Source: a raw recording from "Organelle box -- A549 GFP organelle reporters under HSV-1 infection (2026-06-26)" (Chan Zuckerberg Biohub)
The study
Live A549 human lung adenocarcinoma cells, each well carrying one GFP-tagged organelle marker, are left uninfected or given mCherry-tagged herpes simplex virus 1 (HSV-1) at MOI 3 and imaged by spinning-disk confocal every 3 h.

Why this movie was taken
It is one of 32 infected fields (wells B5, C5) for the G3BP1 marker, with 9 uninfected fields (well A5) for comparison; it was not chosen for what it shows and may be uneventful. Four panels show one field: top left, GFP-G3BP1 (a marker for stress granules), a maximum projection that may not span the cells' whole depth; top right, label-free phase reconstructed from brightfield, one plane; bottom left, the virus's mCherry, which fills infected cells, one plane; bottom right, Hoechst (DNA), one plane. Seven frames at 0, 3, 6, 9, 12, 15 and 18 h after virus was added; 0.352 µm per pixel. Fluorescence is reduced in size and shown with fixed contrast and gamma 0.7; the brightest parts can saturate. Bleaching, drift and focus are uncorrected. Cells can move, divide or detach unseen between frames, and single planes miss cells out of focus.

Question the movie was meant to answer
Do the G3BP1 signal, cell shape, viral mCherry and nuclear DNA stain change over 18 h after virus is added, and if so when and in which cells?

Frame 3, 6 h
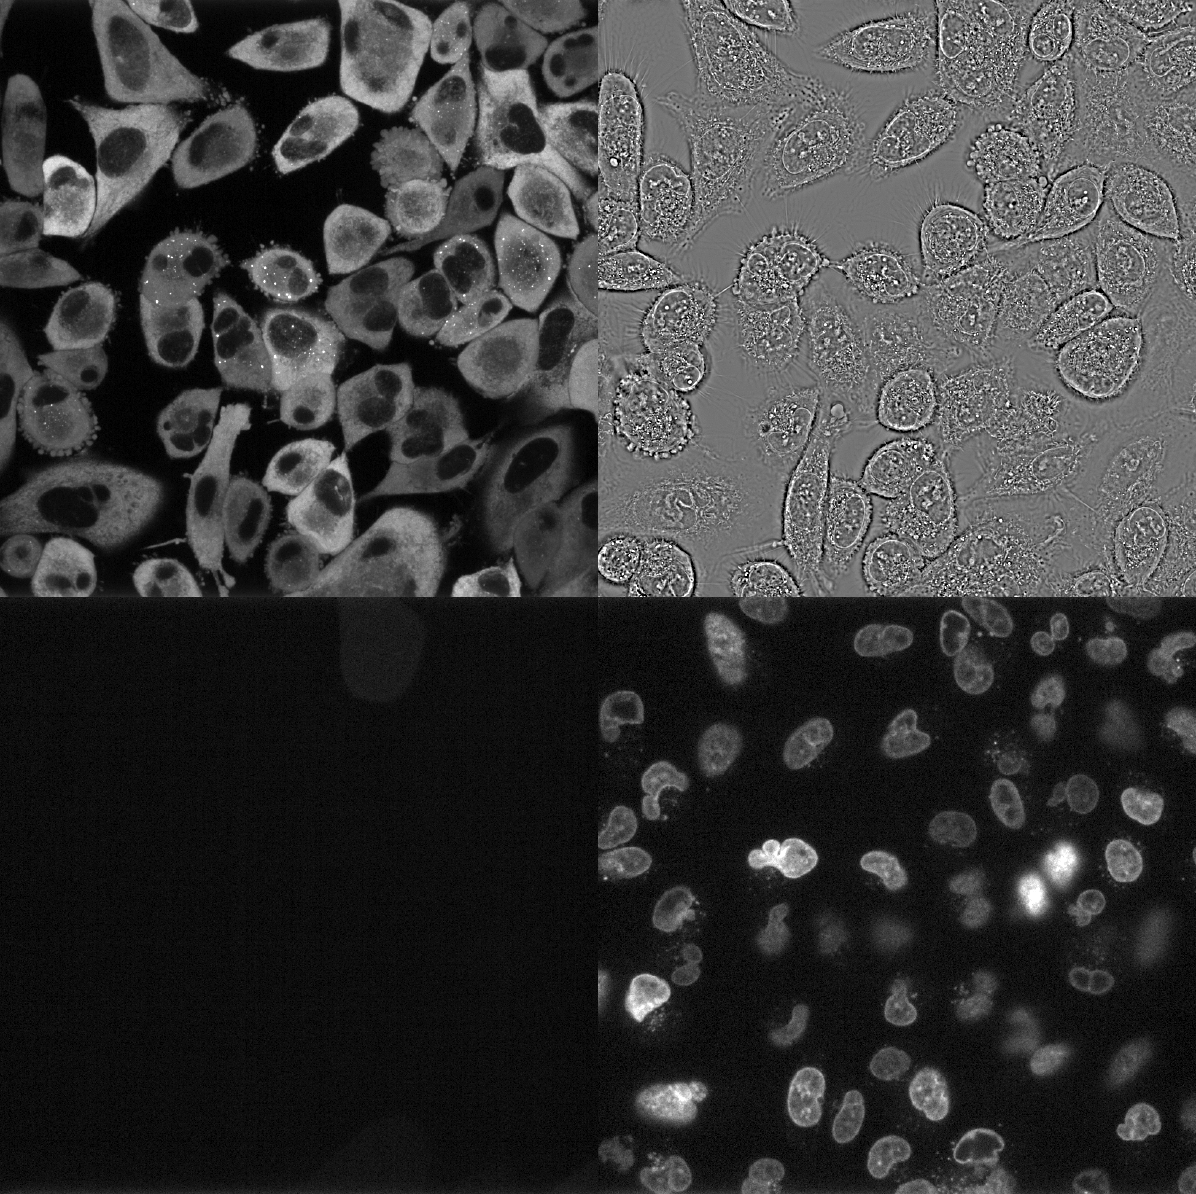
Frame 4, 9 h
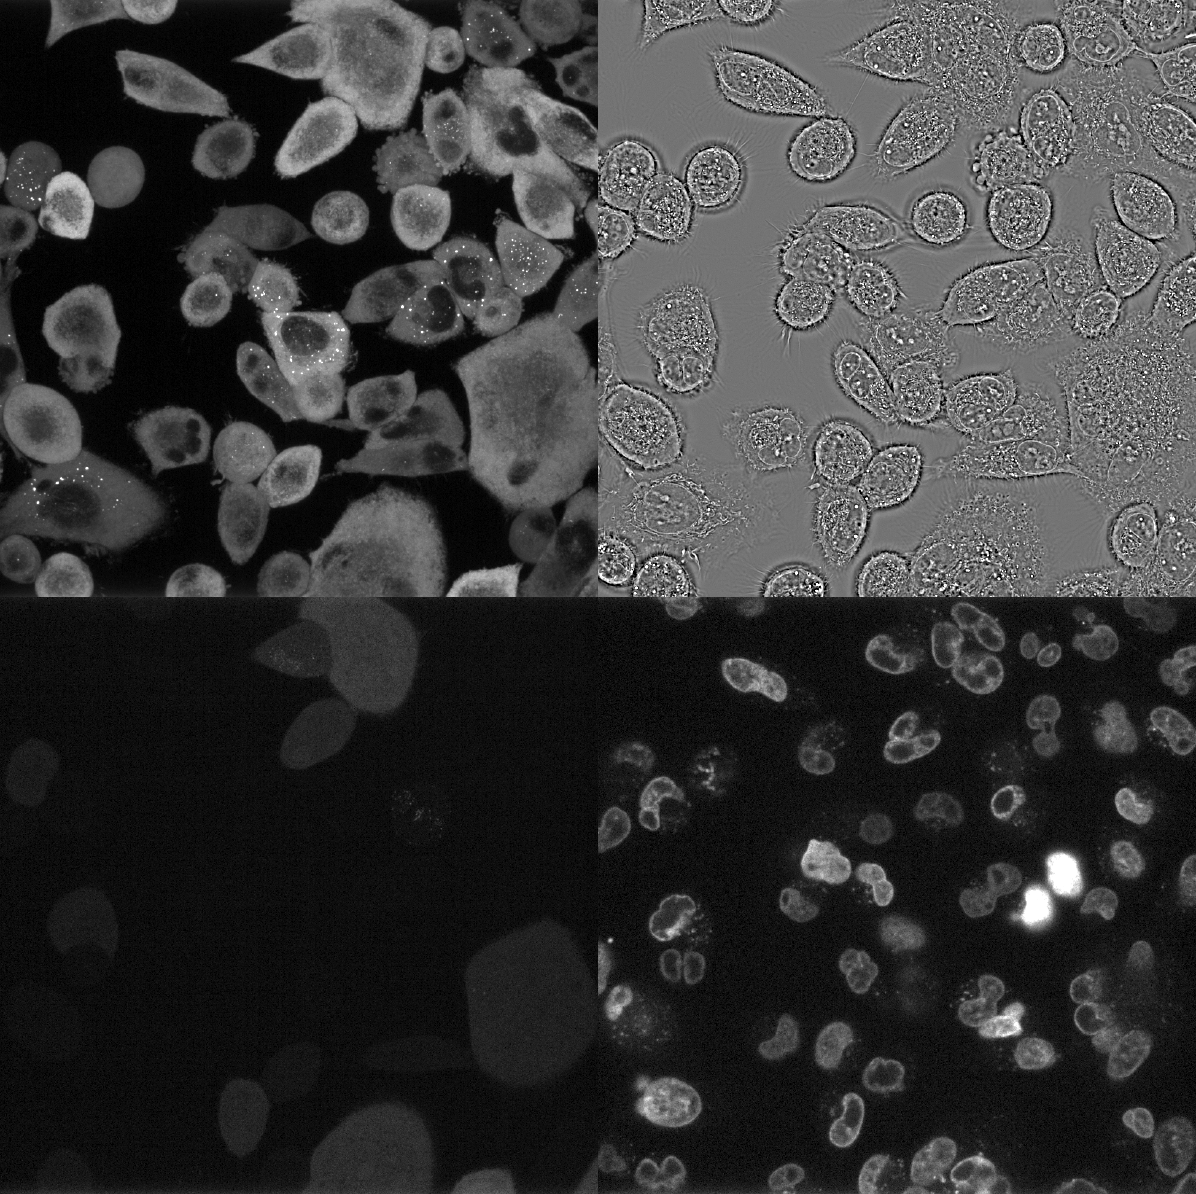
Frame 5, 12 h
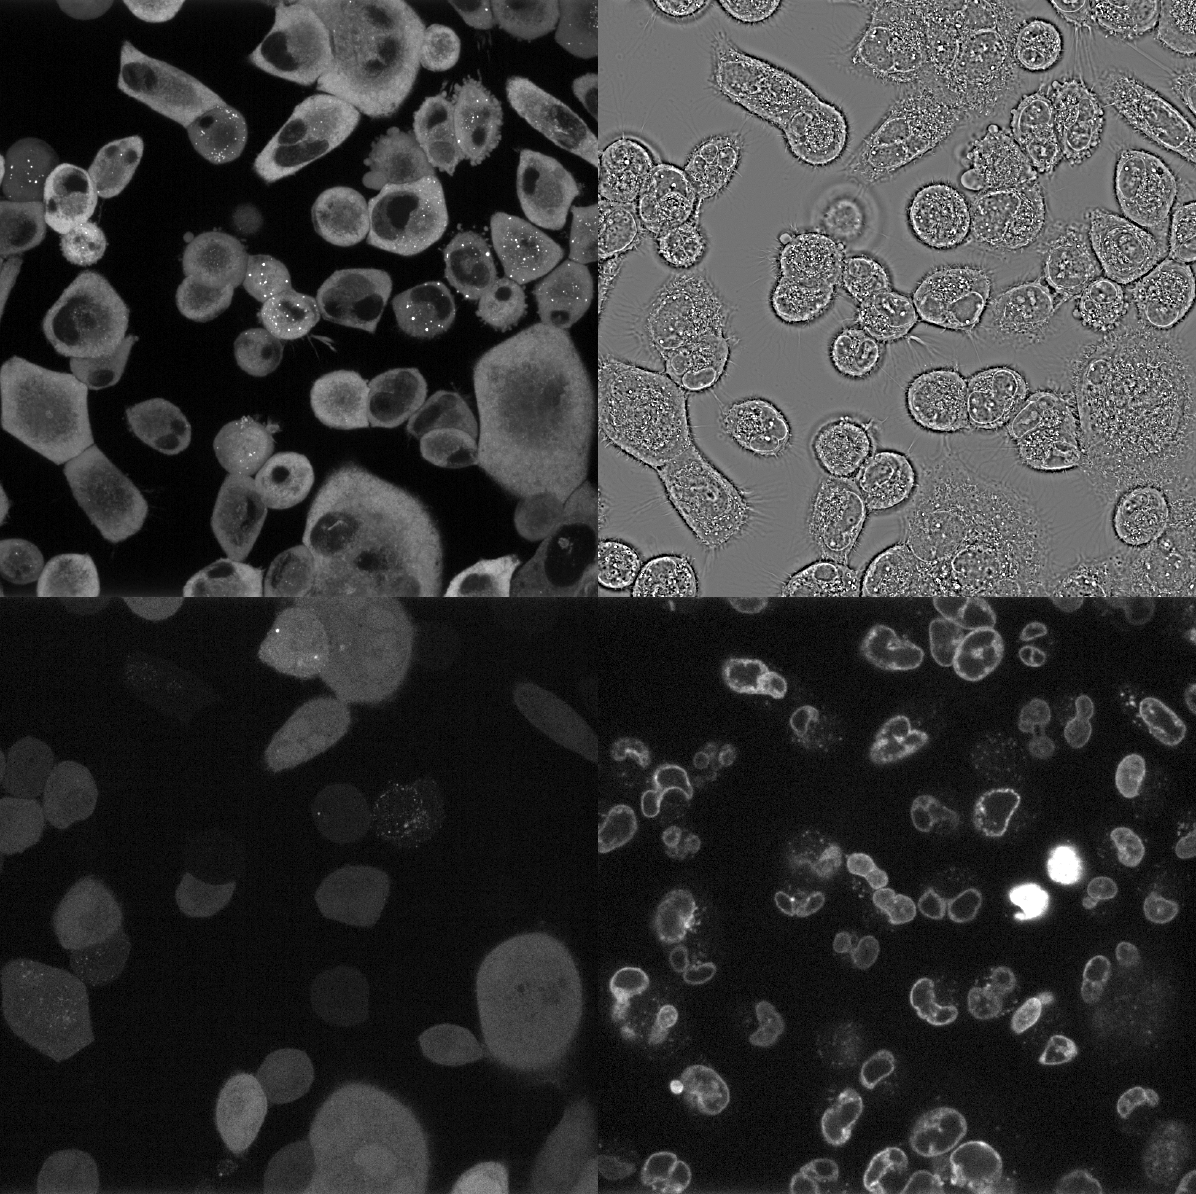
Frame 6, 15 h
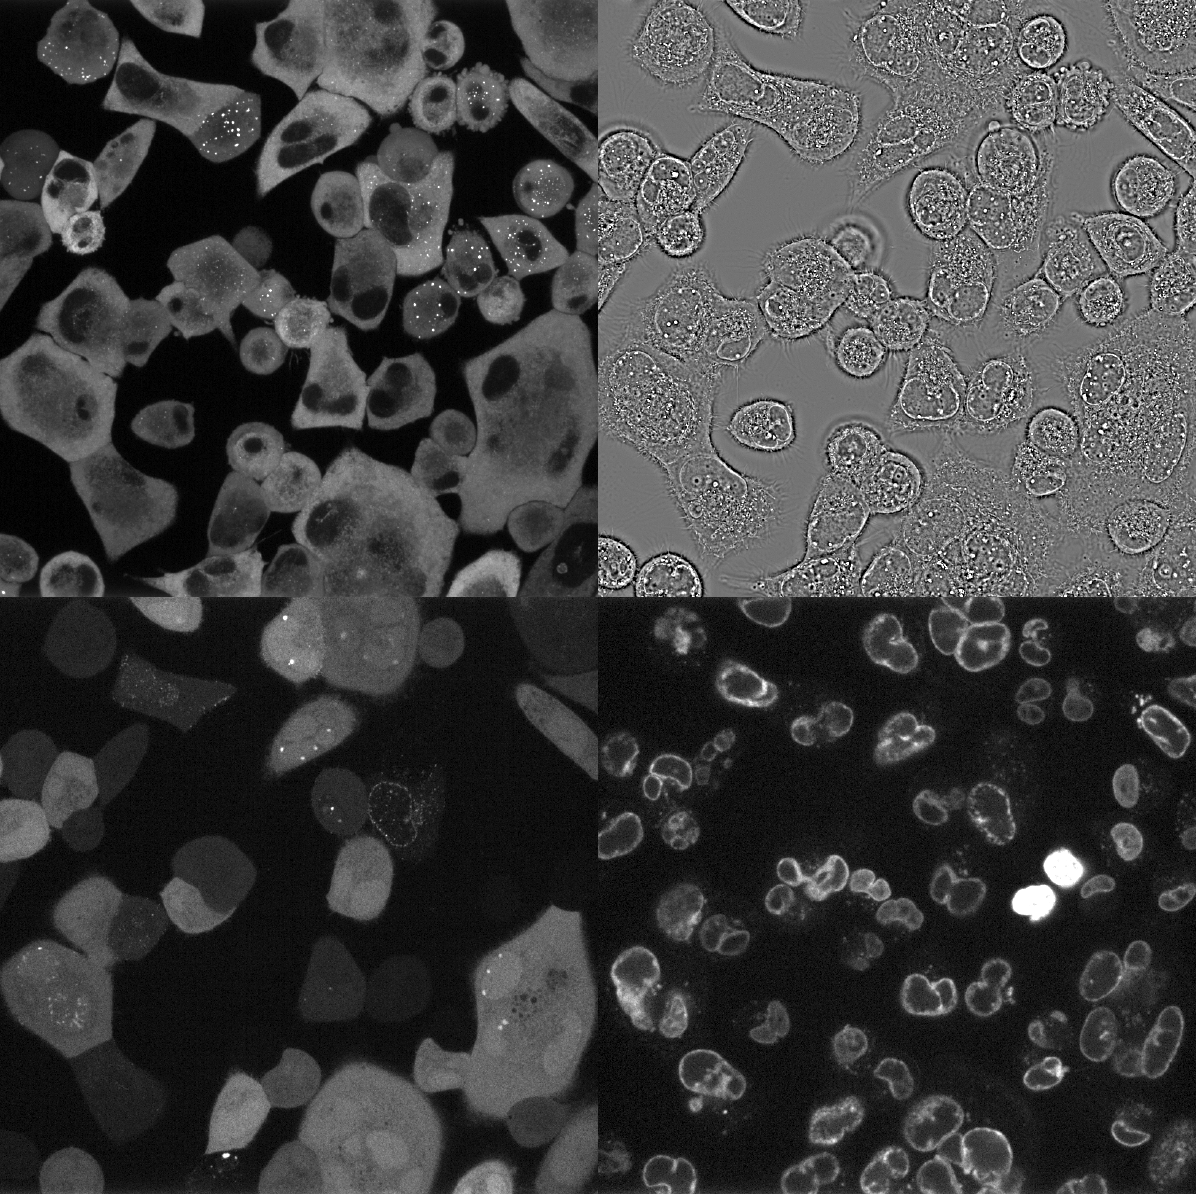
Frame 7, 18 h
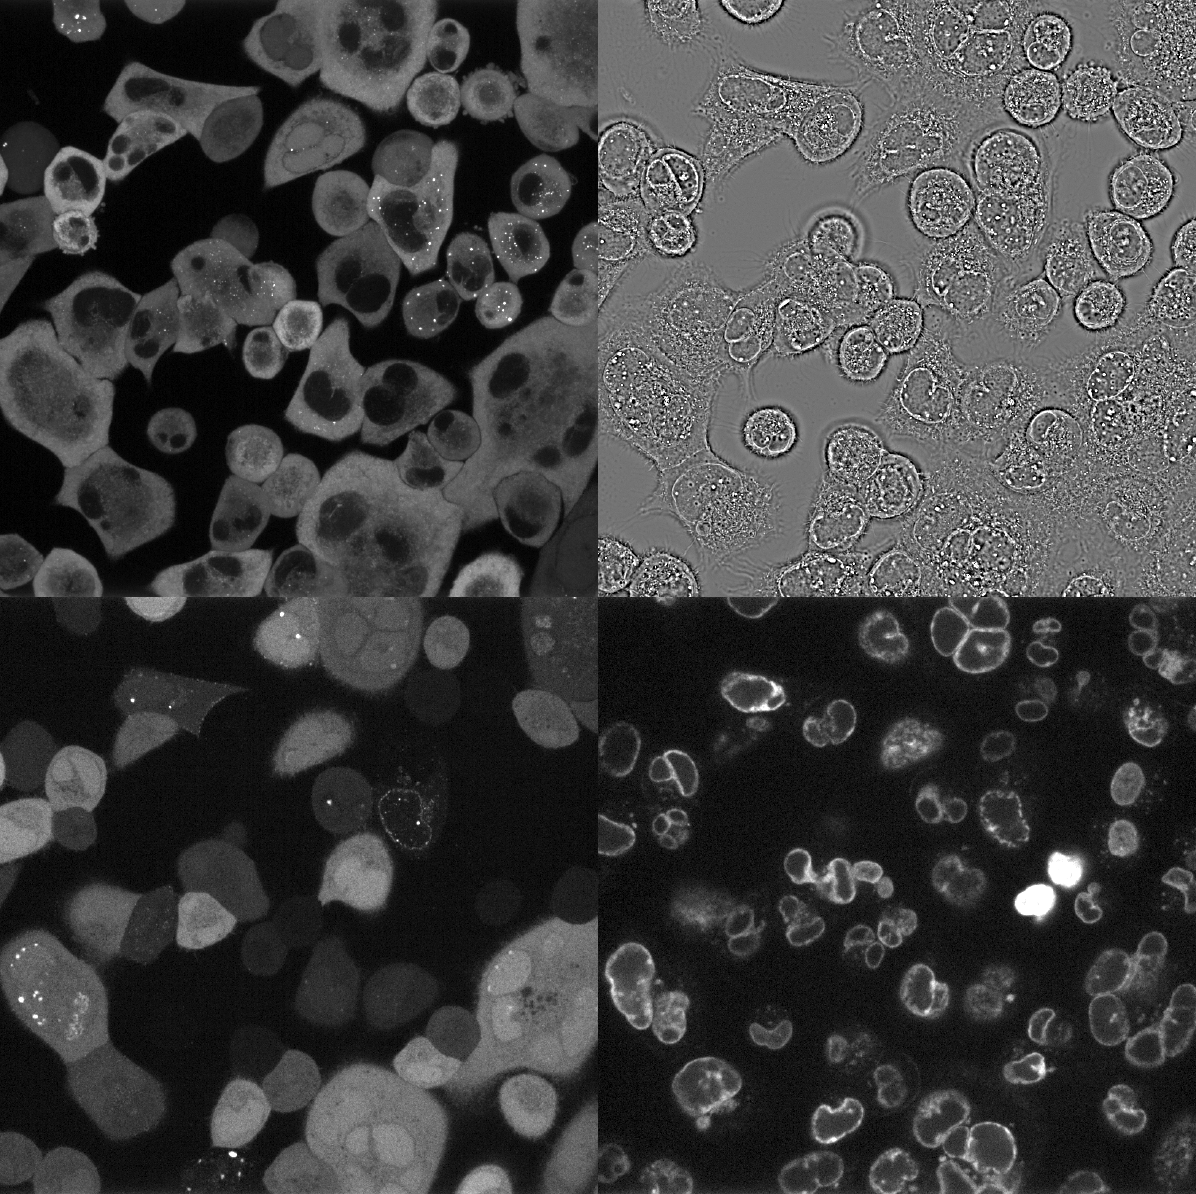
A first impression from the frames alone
G3BP1 abruptly loses nuclear exclusion in flat infected cells between 15 and 18 h. Seen: nuclei that held about an eighth of the cytoplasmic GFP at 15 h match the cytoplasm at 18 h. Over the same interval the cytoplasm dims and the Hoechst stain turns mottled, yet the nuclear outlines remain and the cell stays flat and attached. A neighbour fills only to about half, so cells may be caught at different stages. Known: G3BP1 is reported in nuclei of HSV-1-infected Vero cells, and wild-type HSV-1 dilates nuclear pores there, as cited in the notes. Inference: the nuclear barrier leaks late in infection, or viral factors draw G3BP1 in. The cytoplasmic dimming fits protein moving between compartments rather than new synthesis. Rounded cells can lose a nuclear shadow through projection, but this cell is flat.

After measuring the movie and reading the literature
Some infected cell nuclei suddenly admit cytoplasmic G3BP1
Late in herpes simplex infection, a few cells that carry the virus's red protein (8 picked out in four fields, 3 of them flat and fully changed) went from keeping the protein G3BP1 out of the nucleus to having it there at up to cytoplasmic level; why is untested.

The decisive tests were not possible: there is no z-stack, inert reporter or lamin label here. What follows establishes a change in where G3BP1 signal lies; its cause is inferred.

In uninfected A549 cells the nucleus holds about 0.1-0.2 of the surrounding G3BP1 signal throughout. The named infected cell keeps that exclusion at 12 and 15 h (N/C 0.13, 0.12) and has lost it at 18 h (1.21). Cytoplasm falls by almost half as the nucleus rises about fivefold. Not all of this is movement between compartments: summed GFP fell 19% against 7% for the field, and summed single-plane mCherry fell 13%, so damage or a focus change may contribute.

The GFP panel is a maximum projection, which can hide a dark nucleus under cytoplasm. That is unlikely in this cell: it is flat, three lobes reach one level, and each has a thin dark rim. A large edge cell fills completely and also has a rim. A neighbour stands at about half, with equal lobes.

Five more cells in three of three other infected fields changed between 12 and 18 h. Of the eight, three are flat and complete, two flat and partial, and three less flat, so that projection is not excluded there; one of these rounded up in the same interval. Two of two with a later frame stay filled. Two uninfected fields showed none, though the measure flagged a mitosis, so it can detect real mixing.

Specificity to infected cells is not established by counting. Automated hits were 16 of 143 mCherry-positive and 10 of 125 mCherry-negative nuclei in infected wells, inflated by rounding. All eight accepted cells are mCherry-positive, but I zoomed mainly on such cells; five of thirteen zoomed were not accepted.

Hoechst mottling is not part of the event: it preceded it in the focal cell, and three filled nuclei elsewhere keep a smooth ring.

Near-equal levels and late onset favour passive leakage. Electron microscopy supports HSV-1 damage to pores and envelope (PMC6584977); late leakage is measured in adenovirus and parvovirus infection (PMC8657697, PMC9773396). The main rival is selective entry: the nearest paper, PMC11998503, reports nuclear G3BP1 with ICP0 and ICP4 in HSV-1-infected Vero E6 cells. Early cell death could be the trigger. mCherry, already nuclear, cannot decide.

No paper accompanies the data. What remains new is the live, one-interval loss of exclusion in single HSV-1-infected A549 cells; older work on pore gating was not reachable in the open search.

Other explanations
1. Selective G3BP1 entry or retention, or blocked export, about 20%. For: nuclear G3BP1 with ICP0/ICP4 in HSV-1-infected Vero E6 (PMC11998503); N/C patches slightly above 1. Against: late onset, most nuclei stay dark, no concentrated nuclear compartment. Untested.
2. Early cell death that opens the nucleus, about 18%, and may be the trigger of a leak. For: late, few cells, c1's GFP and mCherry sums fall and its phase edge fades. Against: cells stay attached, still hold mCherry, Hoechst mass unchanged in c1. No death marker.
3. Projection of overlying cytoplasm, or focus: about 5% for c1, c3 and field_B_5_15 (457,360), which are flat, uniform and as bright as the cytoplasm (rim seen in c1 and c3); perhaps 20-30% for the three less flat cells. It explains many automated hits.
4. Mitotic envelope breakdown, under 1%: the measure flags an uninfected mitosis, but the infected cells keep interphase outlines.
5. mCherry bleed-through: excluded in practice, since mCherry-bright nuclei were GFP-dark one frame earlier.

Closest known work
Nearest: PMC11998503 (opened). PRV IE180 draws G3BPs into the nucleus; the text for Fig 2D reports nuclear G3BP1 with ICP0/ICP4 in HSV-1-infected Vero E6 at 12 h. Same: nuclear G3BP1 in HSV-1 infection. Differs: fixed cells, another line, binding proposed, no timing per cell. Left as new: the live, one-interval change in single A549 cells.
PMC6584977 (opened): HSV-1 impairs nuclear pores and envelope by EM, helped by Us3. Same: candidate cause. Differs: structure only, no live exclusion in the passages read.
PMC8657697 (opened): adenovirus 5 raises nuclear permeability to 70 kDa dextran, in a study using A549. Differs: virus, assay.
PMC9773396 (opened): parvovirus raises envelope permeability late; Cdk1 and caspase-3 inhibitors prevent it. Differs: virus.
PMC6107581 (opened), PMC5378911 (opened), PMC13431489 (opened): HSV-1 inner nuclear membrane, chromatin channels, G3BP1 in DNA sensing; no loss of exclusion in the passages read.
PMC7616147 (not opened; abstract): says nuclear egress leaves the envelope intact, the opposing view.

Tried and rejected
Automated nuclear/ring ratio: rejected as a frequency estimate, because it rises in mCherry-negative rounded cells as well (field medians 0.3-0.7 from 6-9 h). Transition count: 5 of 16 mCherry-positive hits were among the accepted cells; c2, c3 and one field_B_5_15 cell were missed by it. The 10 mCherry-negative hits were seen only as thumbnails, so 'all accepted cells are mCherry-positive' partly reflects which cells I zoomed.
Zoomed and not accepted, 5 of 13: main (564,130), which contracted and rounded; field_C_5_10 (344,130) and field_B_5_15 (512,482), rounded, ambiguous; field_C_5_11 (about 500,210), whose bright 'nucleus' has no Hoechst ring; field_C_5_10 (about 340,70), Hoechst clumped and no earlier dark frame.
Patches in checks that fell outside cells (N/C such as 4.9 or 18, and the mCherry N/C values) were not used. Four uninfected movies and the other archive fields were not opened (limit of 5).

